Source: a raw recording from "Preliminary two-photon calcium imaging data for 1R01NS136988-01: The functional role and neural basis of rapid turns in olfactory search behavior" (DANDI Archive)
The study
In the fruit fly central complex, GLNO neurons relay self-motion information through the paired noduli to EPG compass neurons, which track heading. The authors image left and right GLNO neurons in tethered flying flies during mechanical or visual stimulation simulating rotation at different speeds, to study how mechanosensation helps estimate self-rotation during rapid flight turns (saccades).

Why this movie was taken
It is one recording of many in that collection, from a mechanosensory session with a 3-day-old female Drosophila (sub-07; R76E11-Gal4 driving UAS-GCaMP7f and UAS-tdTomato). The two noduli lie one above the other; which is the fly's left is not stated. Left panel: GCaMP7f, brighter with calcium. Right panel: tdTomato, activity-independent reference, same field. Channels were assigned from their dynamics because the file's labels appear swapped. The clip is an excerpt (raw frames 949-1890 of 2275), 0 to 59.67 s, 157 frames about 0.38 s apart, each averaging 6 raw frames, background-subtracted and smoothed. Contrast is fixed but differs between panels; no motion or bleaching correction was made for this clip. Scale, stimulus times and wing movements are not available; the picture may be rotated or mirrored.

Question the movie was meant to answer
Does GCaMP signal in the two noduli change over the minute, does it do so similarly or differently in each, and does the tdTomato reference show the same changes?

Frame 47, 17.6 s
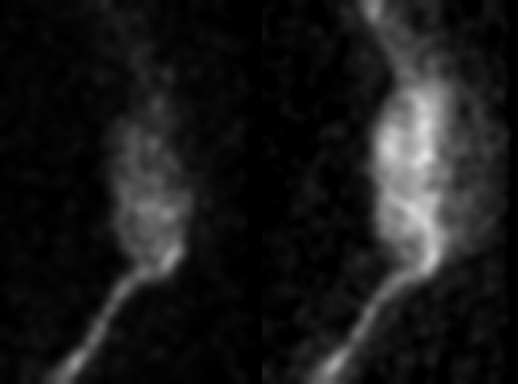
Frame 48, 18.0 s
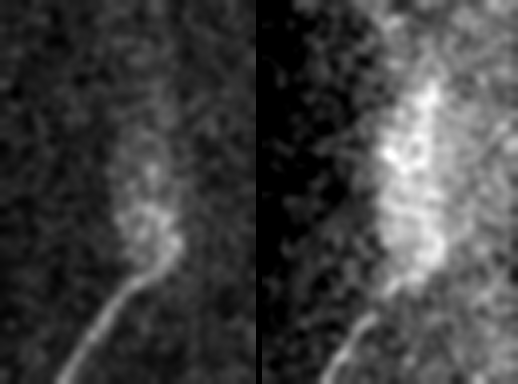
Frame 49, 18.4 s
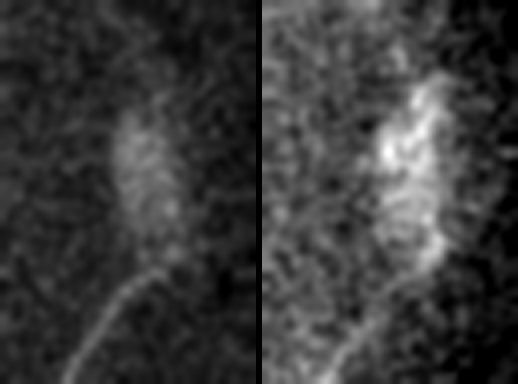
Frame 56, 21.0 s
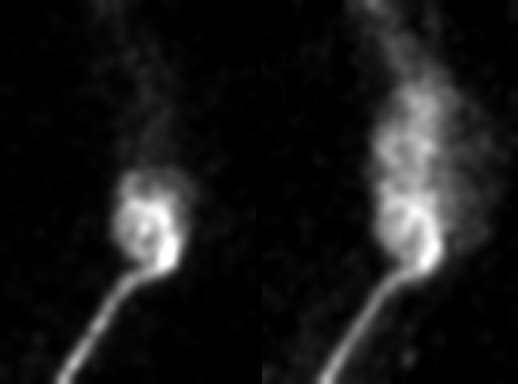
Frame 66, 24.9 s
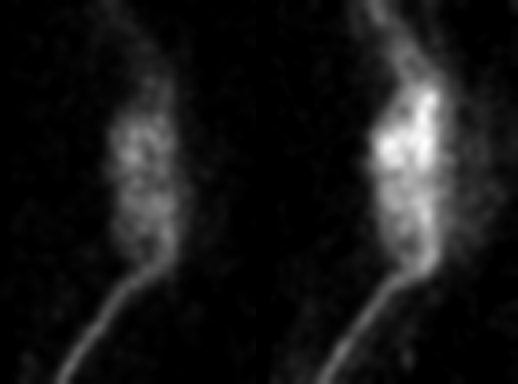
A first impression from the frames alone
A shared quiet state: the upper side does not rebound when the lower falls silent. Seen: in several lulls both noduli sit near their floor for up to about 1.5 s, and the lower side often fires next. Simple reciprocal inhibition with steady excitation predicts a rebound of the upper side. Inference: each side needs its own excitation, so the system has at least three states (lower on, upper on, both off), and the off state may mean no rotation drive.

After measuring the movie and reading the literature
Both sides of a turning signal fall quiet
In one fly, two mirror-image groups of brain cells thought to report turning usually take turns being active, but three times in a minute both stayed near their lowest level for about 1.5 to 2 seconds, and the side that had just gone quiet was the next to become active.

What cannot be tested comes first: neither stimulus nor wing movement is in the file, and no cell was silenced. What the lulls mean is therefore untested.

GLNO neurons contact the PEN neurons that are thought to shift the fly's compass. In this clip the two noduli mostly oppose each other (r = -0.55). The first reader's three lulls, at 12.6-13.8, 22.2-23.3 and 28.7-30.2 s, are all present: both sides within 20% of their range above the floor for four, four and five frames, whichever percentile scaling is used. The tdTomato residual and position are normal, though dimming of 10% or less would be hard to see.

The upper side is not wholly flat: it rises by a mean of 10-11% of its range in two lulls and not in the third. Nor is missing rebound the rule: 3 of 9 lower falls here, 8 of 103 clean falls in six movies; 80 of 103 have the other side above half its range. Long lulls at the same cut-off occur in 1 of 5 other movies, at a looser one in 3 of 5, and in neither case in the same fly's other recording.

All three lulls are followed by the lower side again, as a pause in a one-sided drive would give. Pure reciprocal inhibition with steady excitation predicts more rebound, so that part of the reader's argument holds. Separate excitation does not follow: inhibition with a varying common drive or threshold gives the same traces. Nor do three states. No low-low cluster was found in six movies, although the method also finds one in a graded simulation and so separates the models poorly. Against my reading, this movie's traces move slowly in that corner, as dwelling would; against theirs, joint quiet is not in excess of shifted traces. My earlier estimate that drive ended a second before the floor failed on varying the decay and is withdrawn.

Processing: averaging six raw frames (0.38 s) cannot create lulls of four or five frames but could hide brief events. Floors lie above display zero, and saturation affects only peaks. The excerpt sets the floor, which need not be silence. Whether activity lay outside the imaged plane is unknown.

The nearest paper opened shows P-EN flip-flopping with turning in walking flies, with a roughly constant left-right total. What is left as new is narrow: in one recording of GLNO in flight, three long joint lows.

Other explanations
1. Mutual inhibition with steady excitation of both sides. Predicts rebound after release; 3 of 9 lower falls here (8 of 103 falls overall) lack it, but 80 of 103 show it, so it fits most events and is disfavoured only as the sole mechanism. With a falling common drive or a threshold it fits all; the weak U rise in 2 of 3 lulls could be disinhibition. About 20%. 
2. Discrete third (off) state. For: slow movement in the corner in this movie, 1 of 6. Against: no corner cluster in 6 of 6, no excess of joint quiet. About 10%. 
3. Transit between sides prolonged by indicator decay. Fits one- or two-frame lows elsewhere; not these lulls, which return to the same side in 3 of 3. About 5%. 
4. Flight stop or stimulus gap: both would act through drive falling to zero, so they are included in the main explanation; untestable here. 
5. Focus, motion or gating: under 5%; reference residual and position normal, with limited sensitivity below about 10-20%.

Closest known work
PMC5440168 (opened; Turner-Evans 2017) is nearest. Same: paired noduli, left-right 'flip-flopping', there correlated with angular velocity; rectified velocity input in their model. Differs: P-EN cells, walking. P-EN are half-maximal near 0 deg/s with a roughly constant left-right total while walking, and spike at 3.9 +/- 2.6 Hz standing; here the summed signal varies (CV 0.33-0.44) and nears the floor in 3 lulls. Left as new: only a description in GLNO during tethered flight, of one recording with long lulls. 
PMC9477501 (passages opened): GLNO input to PEN neurons; no GLNO activity in the passages read. 
PMC7793622 (passages opened): LNa nodulus inputs tuned to airflow direction; other cell type. 
PMC6283239: not opened. 
A 2023 preprint on rotational velocity and the fly compass is recalled from memory and was not found; it may already show this.

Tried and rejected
Drive stopping a second before the fluorescence floor: withdrawn, 0-2 frames and dependent on decay factor. Separate third cluster: 0 of 6, test not fully discriminating. Excess of joint quiet: none; overall rarer than shifted traces in 6 of 6, long runs rarer in 4 of 6 and not different in main and sub-22. Slow falls predicting no rebound: the three are 0.73-0.77 s against 0.52-0.57 s for immediate handovers, but one lower fall of 1.07 s did rebound (0.61); pooled Spearman -0.22, p = 0.025, no single movie significant, two of six of opposite sign. Stimulus rhythm: weak autocorrelation peaks in main (0.12-0.25), so gaps could not be placed.

